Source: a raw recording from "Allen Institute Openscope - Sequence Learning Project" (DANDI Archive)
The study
Head-fixed mice on a running wheel passively watch three 2 s greyscale natural movie clips (A, B, C) while two-photon microscopy images four visual cortical areas at two depths each. Random-order sessions come before and after training on the fixed sequence A-B-C. The study asks whether cortical neurons come to predict a learned sequence.

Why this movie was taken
It is one of many recordings, not chosen for what it shows, from a random-order session after 5 recorded training sessions. Awake female mouse 703102, 149 days old, Cux2-CreERT2;Camk2a-tTA;Ai93(TITL-GCaMP6f); lateromedial area (LM), 261 µm deep, 31 min into the session. GCaMP6f in upper-layer excitatory neurons brightens when a cell fires. Left: fluorescence, fixed contrast. Right: same field as dF/F against each pixel's median in this clip, black 0% to white +60%; flickering speckle is noise. 142 frames, about 0.42 s apart (4 raw frames averaged), 0 to 59.32 s; 1.21 µm per pixel. Motion-corrected, cropped, shrunk, smoothed; single plane. Stimuli every 2 s, the first from -1.2 s, then from 0.8 s: A, A, C, grey, B, A, C, A, B, C, C, grey, C, C, A, grey, grey, C, B, C, B, grey, A, B, C, grey, C, C, grey, grey, grey. Running speed: 0 cm/s throughout.

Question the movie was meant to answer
Which cells, if any, change brightness, when, and is there any relation to the clips or grey screen?

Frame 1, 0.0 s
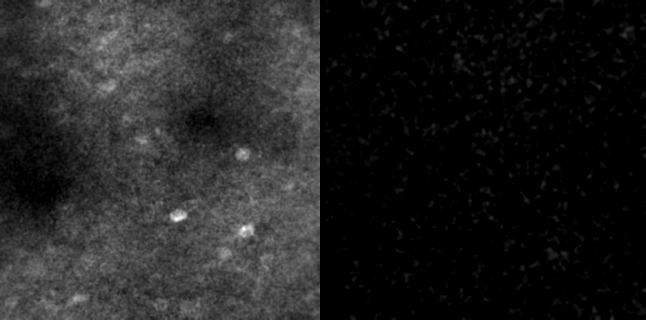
The tissue is the lateromedial area (LM), a higher visual area that receives much of its input from primary visual cortex. At this depth, probably lower layer 2/3 near layer 4, Cux2-driven GCaMP6f fills excitatory neurons. When one spikes, calcium enters through voltage-gated channels and binds the sensor, which brightens quickly and fades over several hundred milliseconds, so a burst should appear here for only a few frames. Isolated single spikes will mostly be missed: under typical population-imaging conditions, in this and related mouse lines, often fewer than 10% were detected [PMC8060029]. Upper-layer excitatory cells usually fire sparsely because local inhibition holds them below threshold, and many respond to only particular moments of a natural movie.

The clips now come in random order after training on A-B-C, so this stretch can show whether cells follow a clip or grey screen, but with few repeats it can only hint at learned prediction.

Clip A has been on for 1.2 s and the mouse is still. The population is near its resting level: dF/F shows only faint speckle, with no cell-shaped rise. Three cell bodies stand out in raw fluorescence but not in dF/F, so they are at about their usual level, through high sensor content, high resting calcium or steady firing. Diffuse glow between them comes from neuropil and out-of-focus cells; the dark areas are probably shadows of overlying blood vessels.

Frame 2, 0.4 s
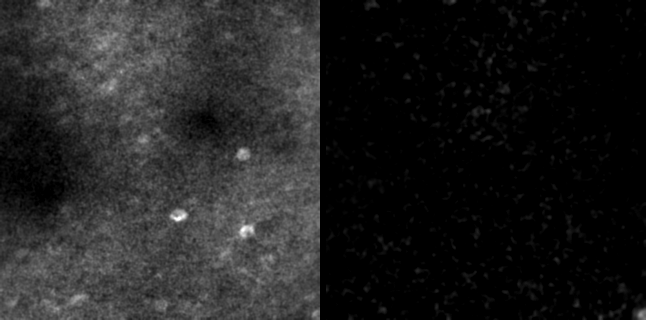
One neuron at the extreme lower-right edge of the field has probably just fired. A soma-sized spot there, absent at 0.0 s, now stands out in both raw fluorescence and dF/F. A rise within one 0.42 s step fits calcium entering during a spike or short burst and binding GCaMP6f. The three bright cells have hardly moved, which argues against a sideways shift carrying this cell into view, but it is cut by the border and a small change in focus could contribute. A decay over the next frames would support firing.

Clip A is 1.6 s in, so the cell may be driven by a late moment of that clip, but one event cannot separate this from spontaneous firing. The rest of the population stays near baseline, including the three bright cells, so any response here is sparse. One of those cells shows a dim centre, consistent with GCaMP being largely excluded from the nucleus.

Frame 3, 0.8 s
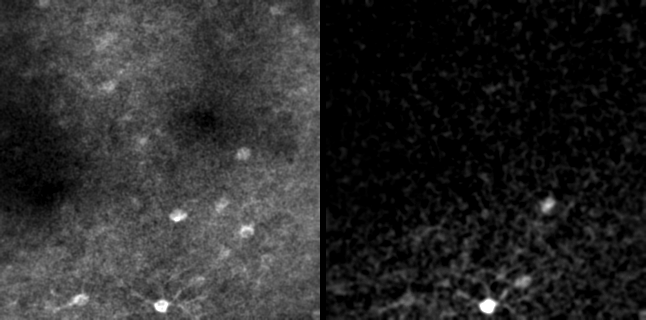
Several neurons in the lower half of the field have probably just fired together. The strongest, near the bottom edge, exceeds the +60% dF/F limit, and its dendrites stand out around the soma. This fits a burst whose spikes also travelled back into the dendrites and opened calcium channels there. Two weaker cells, up and to the right of it, rise in the same step, and a lower-left cell with a visible process rises modestly, by about 20%.

The lower field between the cells brightens too, by about 8% from the frame before. Neuropil holds many axons and dendrites, so many inputs to this patch were probably active at once, and the cells shared that drive. The steadily bright neurons keep their brightness and outline, so a change of focus is not needed to explain the event.

Clip A is just ending and a repeat of A beginning, so the frame cannot assign these spikes to either showing. A shared visual input or a spontaneous population event are both possible. The lower-right edge cell is already fading, as expected after brief firing.

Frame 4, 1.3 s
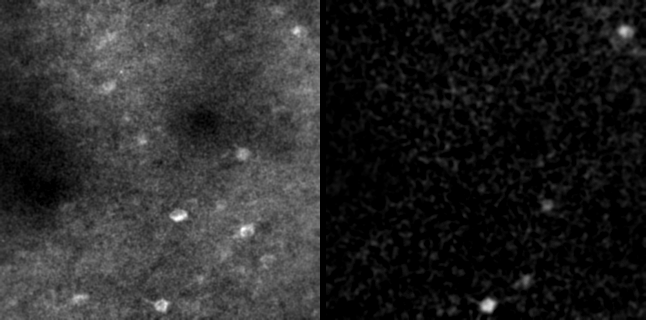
The three lower neurons are now clearing calcium while a different cell, near the upper-right corner, has probably just fired. All three lower cells dim in dF/F but stay above baseline, as expected when spiking stops or slows and GCaMP6f releases calcium as the cell pumps it out. This supports real firing at 0.8 s. The bottom cell stays brightest, consistent with the largest burst, and its dim centre shows again.

Its dendrites have almost vanished, along with the lower-left cell's process and the diffuse glow. Thin branches have a large surface for their volume and can clear calcium faster than the soma, and the shared input has evidently ended, so the whole patch relaxes together.

The upper-right cell rises strongly within this step, about 0.5 s into the second A, late enough for visual input to have reached LM. It could prefer an early moment of A, but the movie missed the first A's onset; the A starting at 8.8 s offers a test. Activity remains sparse.

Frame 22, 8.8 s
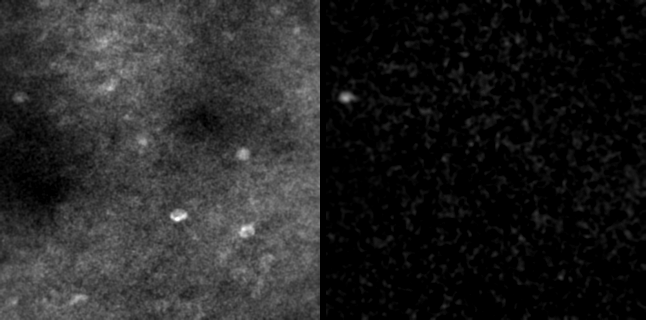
Firing passes between scattered, mostly different neurons rather than building into a shared population response. The three lower cells are back at baseline by 2.5 s, and the upper-right cell has almost faded too, as expected when spiking stops and calcium is pumped out. A neighbour at the right edge is bright late in the second A. A cell beside the left vessel shadow and another in the lower-left corner follow about 1 s into C.

Some firing needs no clip. About 1.5 s into grey, a cell at the top edge and another close to the earlier upper-right cell are bright, though dim at grey onset, so leftover calcium from C cannot explain them. Spontaneous input or a delayed response to C's end could.

By 8.8 s, a cell above the vessel shadow has risen, probably during late B because A is only just starting. The upper-right cell is still quiet, but input from this A has had no time to reach LM, so its test remains open.

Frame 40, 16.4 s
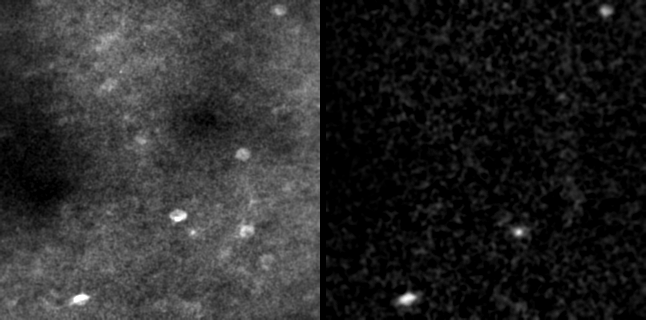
Two neurons now fire repeatedly rather than in one brief burst, while others flicker on and off. A cell near the upper-right corner starts weakly late in C, dips at 13.5 s, is strong from 1.1 s into A and rises again 1.2 s into B before fading at 16.4 s. GCaMP6f would lose most of a single burst's signal in that time, so the cell probably kept spiking across three clips, from prolonged excitatory drive or weakened inhibition, and not at one clip moment. It is not the cell from 1.3 s, which lies about 30 µm away and stayed quiet 0.5 s into the A from 8.8 s, so that cell's suggested preference for early A fails its test.

The lower-left cell rises by 0.3 s into B, with its processes briefly visible, then stays bright with a second rise. dF/F climbs strongly, supporting real firing.

At 11.8 s, 1.0 s into C, a bottom cell fires amid a faint diffuse rise across the lower field. One steadily bright cell, the central-lower one, rises about 1.4 s into the same C, so it can still report spikes. A small spot near it, perhaps a dendrite or soma edge, rises faintly then and strongly late in B. The vessel-shadow cell has not answered this B so far.

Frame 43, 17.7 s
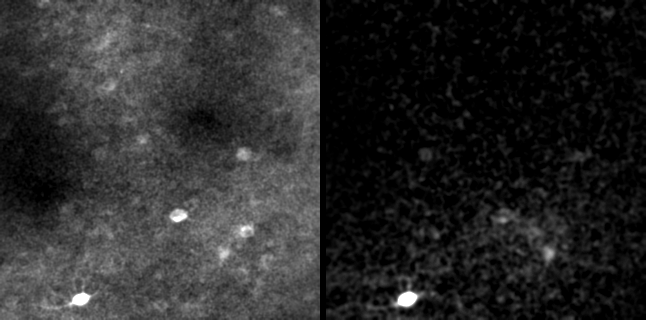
The lower-left neuron has fired a new, much stronger burst about 0.4 s into C. Its calcium had fallen by more than half as C began, so this is a fresh event and not the tail of its activity during B. By 17.2 s its soma exceeds the dF/F limit and several dendrites light up, consistent with spikes travelling back into them and opening calcium channels. By 17.7 s the branches have largely dimmed while the soma stays saturated, probably because thin branches clear calcium faster.

This C happens to complete the trained A-B-C order, while the C at 18.8 s follows another C and offers a useful comparison.

The upper-right cell has almost finished fading. The small spot beside the central-lower cell dropped out in one step, as a brief event can at this frame rate.

At 17.7 s, 0.9 s into C, a lower-right cell brightens and the central-lower cell begins to rise, amid a diffuse increase of about 5% across the lower right. This neuropil signal probably reports shared input reaching that patch.

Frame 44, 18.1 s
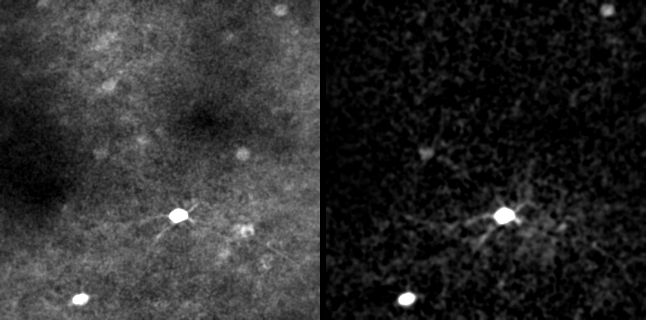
A second neuron has now fired a strong burst, about 1.3 s into C. It is the central-lower cell, one of the three steadily bright ones, which had begun to rise by about 20% at 17.7 s. Within one step its soma passes the dF/F limit and at least four dendrites light up around it, as expected if a burst of spikes travelled back into the branches. The other two steadily bright cells beside it keep their brightness, so this is firing and not a change of focus. The lower-right cell halves, as a brief event should.

The upper-right cell rebounds from near baseline, so it has probably spiked again. Its earlier rise also began late in a C, a tentative match. A cell beside the left vessel shadow rises modestly; it lies well away from the one that fired about 1 s into the first C, so it is not a repeat.

The lower-left soma stays saturated without its branches, still clearing calcium or firing further. These cells peak at different times within C, so they need not share one trigger.

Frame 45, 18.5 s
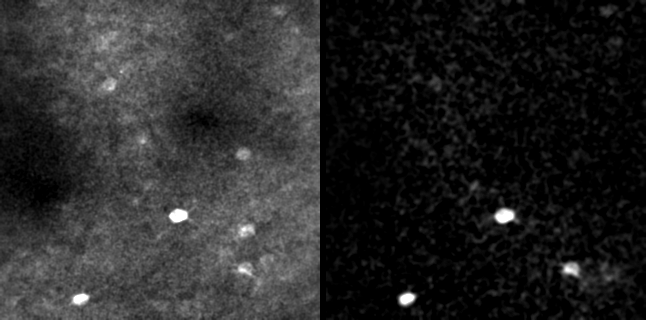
The two strongly active neurons still hold high calcium 1.7 s into C, while briefer events around them hand over from cell to cell. Both somata stay above the dF/F limit, and saturation hides whether they are still spiking. The central-lower cell's dendrites have almost vanished in one step, down to short stubs beside the soma, as expected if thin branches clear calcium faster than the cell body.

A lower-right neuron fires strongly here. It is not the one that rose at 17.7 s, which lies about 30 µm away and has now returned to baseline. Neighbouring cells in this patch therefore answer different moments of the same C, or fire independently within it.

The upper-right and vessel-shadow cells drop almost to baseline in one step, which fits a few spikes at 18.1 s followed by calcium clearance. The steadily bright neurons between them are unchanged, so nothing suggests that the tissue moved. One showing of C cannot tell a response to the clip from coincidence.

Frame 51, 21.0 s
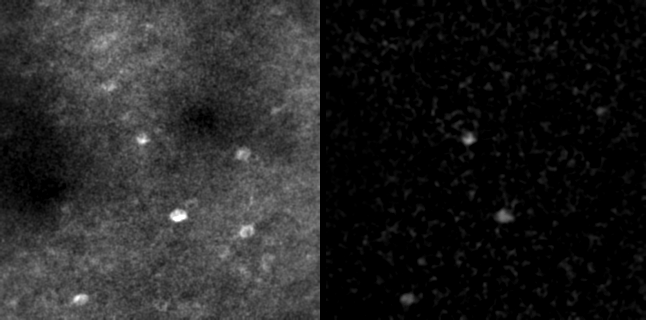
The central-lower neuron has probably fired again at nearly the same point in C, the clearest hint so far of locking to a clip moment. Its calcium fell as the second C began, rose steeply by 1.0 s and passed the dF/F limit at 1.4 s, close to its burst 1.3 s into the previous C. It had also risen 1.4 s into the C at 10.8 s. Two lower-right cells repeat as well, both more weakly: the one from 17.7 s rises at 1.0 s, and the one from 18.5 s rises again at 1.8 s, each near its earlier moment.

The lower-left neuron instead kept clearing calcium, with no new strong burst early in this C. Its burst in B-then-C was therefore not simply a reliable C response; sequence context, adaptation or chance could explain the difference.

A cell between the two vessel shadows burst about 1.8 s into C, with faint dendrites, having been quiet at 1.7 s into the previous C. It has since lost more than half its signal, as clearing would allow. Grey began only 0.2 s ago, so it did not trigger that burst.

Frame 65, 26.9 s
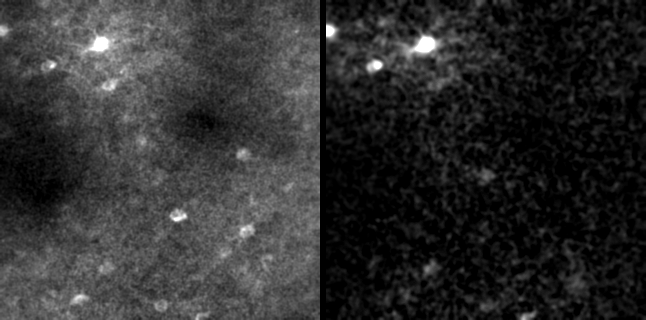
Several neighbouring upper-left neurons have probably just fired together. Between 26.5 and 26.9 s two saturate in dF/F, one with a short dendrite, another brightens strongly, and the neuropil around them rises by about 8%. Shared local input could explain this cluster. A started only 0.1 s ago, too recently to drive it, so late C or spontaneous activity is likelier. The same cells were dark as the preceding C ended at 24.8 s, so late C alone is not a reliable trigger.

Grey brought its own scattered episode. The cell between the vessel shadows saturated 1.1 s into it, so it probably fired again without a clip, and by 1.5 s an upper-left cell and a lower-right corner cell saturated while several others rose.

The central-lower neuron stayed near baseline 1.2–1.3 s into both new Cs. This weakens the C-locking I suggested at 21.0 s. The lower-left cell rose 0.3 s into the C after grey and more weakly 0.4 s into the next, a partial repeat of its earlier C response.

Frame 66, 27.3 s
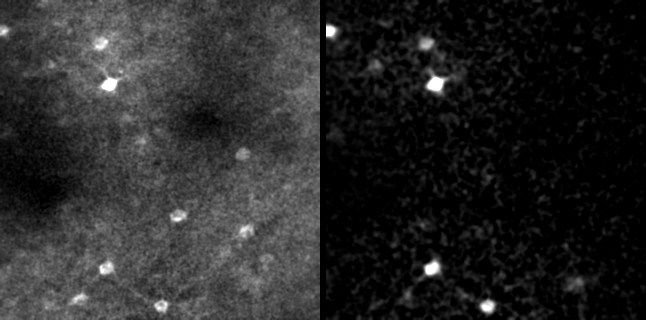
A fresh set of neurons has probably fired about 0.5 s into A, late enough for the clip to have driven them. The strongest lies just below the cell that dominated at 26.9 s. Its soma was already visible then, with a modest rise in dF/F, and now it passes the dF/F limit with two short dendrites lit, so it fired a burst. Two lower-left cells also rise strongly, with a fine process beside them. One is the bottom cell that burst at 0.8 s, now 0.5 s into A where before A was only just starting, so it does not mark one moment of the clip.

The earlier upper-left cluster breaks up unevenly. Its strongest cell and the smaller one to its left lose most of their signal in one step, and the diffuse neuropil rise reverses, as expected if a shared input ended and calcium was cleared. The left-edge cell stays saturated.

The upper-right cell, which rose 0.5 s into A at 1.3 s, shows no clear response here, weakening my suggestion that it prefers early A.

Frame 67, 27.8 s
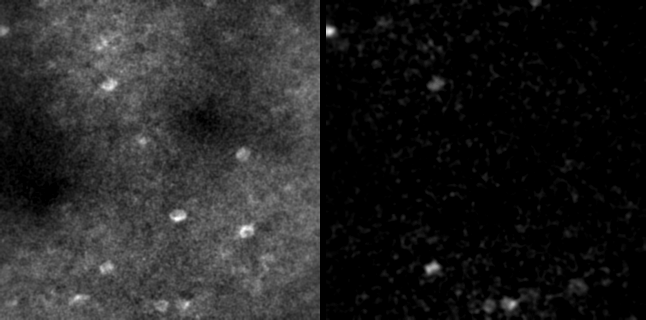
The neurons that lit up about 0.5 s into A are now quieting, 1.0 s into the clip, with no sign of sustained drive. The strongest upper-left cell falls from above the dF/F limit to a modest rise in one step, and its dendrites disappear. Stopped spiking and calcium clearance would produce this: GCaMP6f loses much of a short burst's signal within a few hundred milliseconds, and other cells here also drop by more than half per frame. The cell above it fades too.

The two lower-left cells drop as well, one by about half and the bottom one by more, and the fine process beside them vanishes. Steadily bright neurons elsewhere hold their level, so the fading belongs to these cells. A neighbour just right of the bottom one appears in both raw fluorescence and dF/F and has probably fired about 1 s into A. The left-edge cell remains bright, so it is clearing slowly from a larger calcium load or still spiking.

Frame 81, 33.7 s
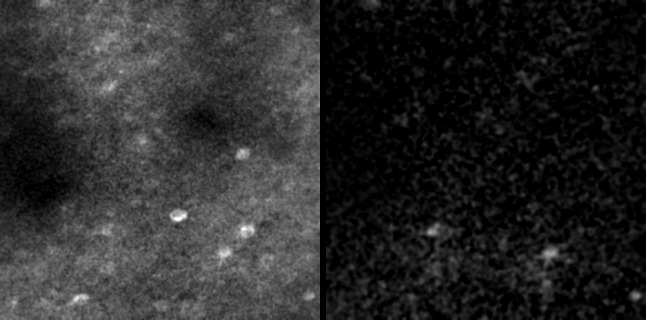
LM stays active through 4 s of grey screen, so these neurons do not need a changing image to fire. The central-lower neuron rises modestly 0.6–1.1 s into grey, further weakening my C-locking idea. The strongest bursts come from two widely separated cells that rise in the same step, 2.8 s into grey: one at the lower-right edge, and the top-edge cell that was active in the first grey. Both exceed the dF/F limit by 3.2 s, well before C starts. The top-edge cell is nearly clear 0.4 s into C, and the edge cell, still saturated as C starts, has cleared most of its calcium by 33.7 s. Spontaneous recurrent input probably drove them. The upper-left cell from 27.3 s flares again late in A and then weakly in grey, so it probably fired several times.

At 33.7 s, 0.9 s into C, a lower-right cell and one well to its left brighten amid a diffuse rise across the lower field. The lower-right cell did this at the same point at 17.7 s, and more weakly at 19.8 and 25.7 s, though not in every C. Shared visual input to this patch could explain that.

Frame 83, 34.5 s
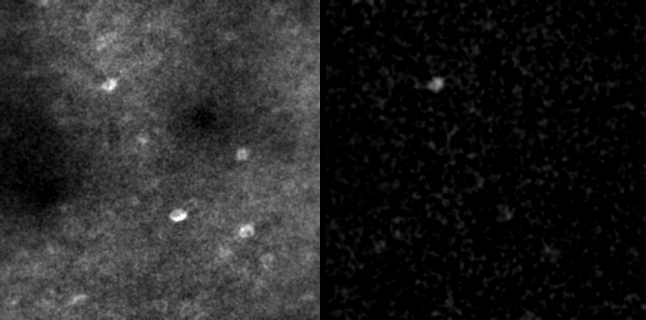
An upper-left neuron, the one that burst 0.5 s into A, has probably fired again 1.3 s into C. It was near its usual level at 33.7 s, rose strongly within one step, and is already fading by 34.5 s. The fast rise and slower fall fit spike-driven calcium entry followed by clearance. Having been active in A, in grey and now in C, this cell shows no clear preference for one clip.

The lower field quiets over the same interval. The lower-right cell dims in two steps, as calcium clearance would allow, while the cell to its left and the lower-right edge cell finish fading. The diffuse glow subsides with them. Cells and neuropil thus rose and fell together around 1 s into C, which suits a shared input better than independent firing.

The central-lower neuron rises by only about 20% at 1.3 s into C, the moment of its earlier bursts. This is a weak repeat at best: its drive here, if it comes from the clip, usually stays too small for a burst.

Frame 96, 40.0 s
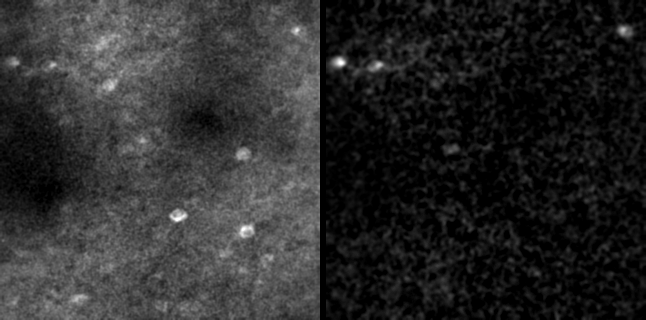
A pair of upper-left neurons is active together 1.2 s into B. A cell near the left edge exceeds the dF/F limit, a neighbour beside it rises strongly, and the neuropil between them lifts faintly. The neighbour belonged to the cluster at 26.9 s, but the left-edge cell is a different one, about 40 µm from the edge cell of that episode. Shared local input may therefore recruit changing combinations. This left-edge cell also burst 1.8 s into the previous B, a tentative match to late B.

A cell up and left of the central-lower neuron gives the clearest slow event. It appears 1.8 s into B, climbs until 0.6 s into C and then dims over about 2 s with one small rebound, so it probably spiked across the change of clip. Two cells beside the steadily bright ones flash 0.1 s into B at 34.9 s, too early for B, and the upper-left cell bursts late in C at 38.7 s.

The upper-right cell from 1.3 s fires 0.7 s into B and is already fading. It rose faintly 0.5 s into the previous B, but fired in A before, so its preference is unclear.

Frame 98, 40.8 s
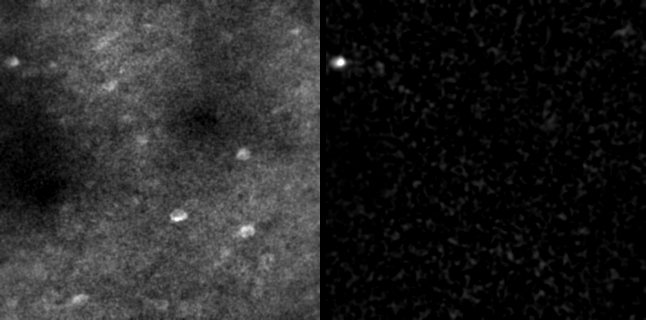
LM has fallen almost quiet by the end of clip B, leaving only the left-edge neuron strongly active. It stays above the dF/F limit for 0.8 s, so it is probably still spiking or clearing an unusually large calcium load; saturation hides which. Its neighbour drops to a faint glow in one step and the weak surrounding neuropil rise subsides. In the cluster at 26.9 s another left-edge cell likewise outlasted this same neighbour. Shared input may start such cells together, but their activity then separates.

The upper-right cell fades in steps from its peak 0.7 s into B and is near baseline by 40.8 s, as expected if spiking stopped and calcium was cleared. Its activity therefore waned while B was still playing, which fits a brief mid-clip response but does not establish one. Grey is only now beginning, so it did not cause this quieting.

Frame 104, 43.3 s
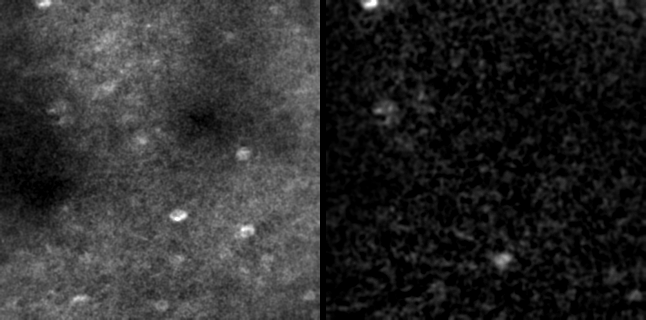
LM again fires strongly without a clip: after the near-silence at 40.8 s, separate neurons become active one after another through 2 s of grey. A small cell left of the lower-right steadily bright neuron rises 0.4 s into grey, holds for nearly 1 s and then fades, as brief continued spiking followed by calcium clearance predicts. The lower-left cell brightens in the same step and dims over the next two. Input evoked by the end of B could explain both early rises.

Top-edge and lower-right-edge cells exceed the dF/F limit 1.3 s into grey and stay bright for at least 0.8 s, so both probably fired bursts, and a separate cell in the lower-right corner fires with them. All three positions were also active in earlier greys: the top-edge and right-edge cells together at 32.0 s, and the right-edge and corner cells at 22.3 s. A top-right cell flashes for one frame.

By 43.3 s, 0.5 s into A, a bottom-central cell and weakly one beside the left vessel shadow rise. The clip could be driving them, but the cell that burst at this point in the previous A stays quiet.

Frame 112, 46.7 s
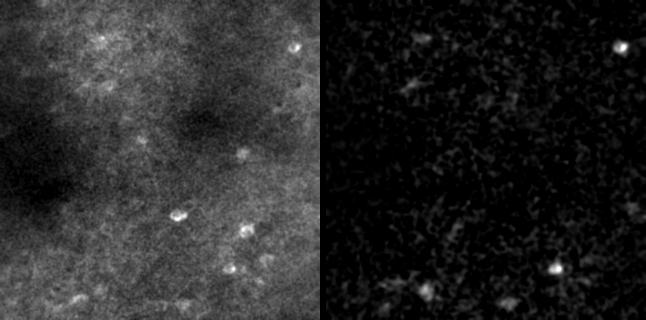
LM nearly falls silent around the A-to-B transition, then separate neurons become active late in B. The top-edge cell clears calcium over about 1.3 s after its burst in grey. The bottom-central cell and the one beside the left vessel shadow are still raised 1.0 s into A but have faded by 1.8 s, consistent with brief firing. At 45.0 s, with B just 0.2 s old, almost no soma stands out.

An upper-left neuron then rises 0.6 s into B and is nearly back to baseline by 46.3 s. A cell near the upper-right corner brightens by 1.5 s into B and strengthens at 1.9 s, so it probably kept firing. It lies about 20 µm from the cell that fired in the previous B and is a separate neuron, so it does not repeat that event.

A lower-right soma and a weaker lower-left one appear in the last step, with fine processes, probably parts of active cells, lighting up nearby. These rises precede C in the trained A-B-C order. Anticipation is possible, but late-B drive or spontaneous firing explains them equally well; the preceding B ended almost quiet.

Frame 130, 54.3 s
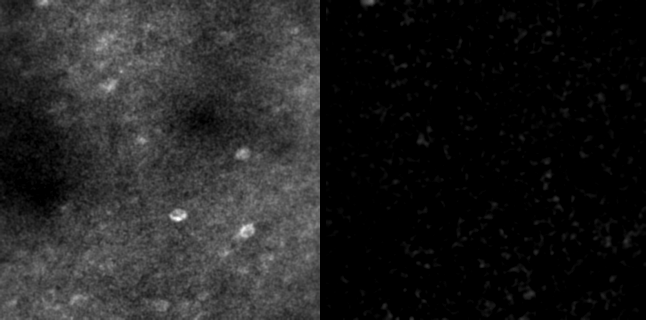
LM becomes quiet apart from a few cells, and the main burst again comes during grey. The upper-right, lower-right and lower-left cells active late in B have lost their signals by 48.0 s, 1.2 s into C. This C completes the trained A-B-C order, yet only an upper-left neuron is strongly active. The lower-left and central-lower cells, both saturated 1.3 s into C the last time this order occurred, show no comparable rise, arguing against a reliable sequence response.

By 50.1 s, 1.3 s into grey, the top-edge neuron has fired a strong burst, with a corner cell following at 50.5 s. Both were also active in the previous grey, while the lower-right-edge cell stays quiet this time. Grey-driven or delayed post-clip firing is therefore possible, though not established. The top-edge cell remains saturated until 1.4 s into C, from continued spiking or a large calcium load, then nearly clears by 53.4 s.

At 52.2 s, 1.4 s into C, a lower-right neuron fires for one frame; it was also active 1.7–1.8 s into two earlier Cs. At 54.3 s, 1.5 s into another C, LM is almost silent; the coming greys offer a test.

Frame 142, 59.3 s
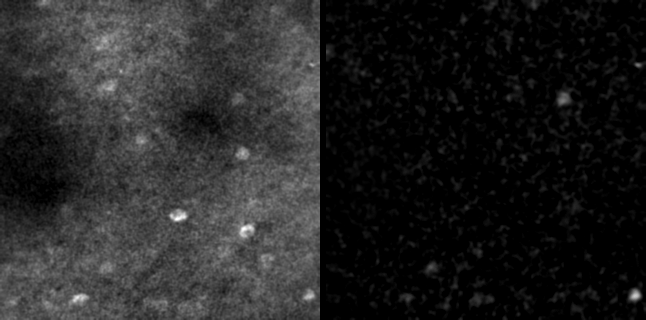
LM keeps firing through 4.5 s of grey, and the top-edge neuron gives the strongest hint yet of a grey-related response. Its burst exceeds the dF/F limit 1.2 s into grey and lights a dendrite, then nearly clears within 0.8 s. The same cell fired 1.3–1.5 s into three earlier greys, but only after 2.8 s in the 4 s grey and not at all in the grey at 20.8 s. It does not visibly burst again later in this one, so a delayed response to the clip ending fits better than a response to grey itself, though chance remains possible.

Several scattered cells rise 0.3 s into grey; late C could have driven them. The one touching the central-lower neuron fades and returns weakly, probably firing again. An upper-left neuron fades gradually over about 1.2 s, as calcium clearance predicts.

A steadily bright lower-right neuron then fires with short dendrites lit. The lower-right-edge cell peaks at 58.9 s and is fading by 59.3 s; it has now fired in four of six grey periods, without a fixed delay. Overall, activity here is sparse: a few cells return at similar moments of a clip or of grey, but none does so every time.

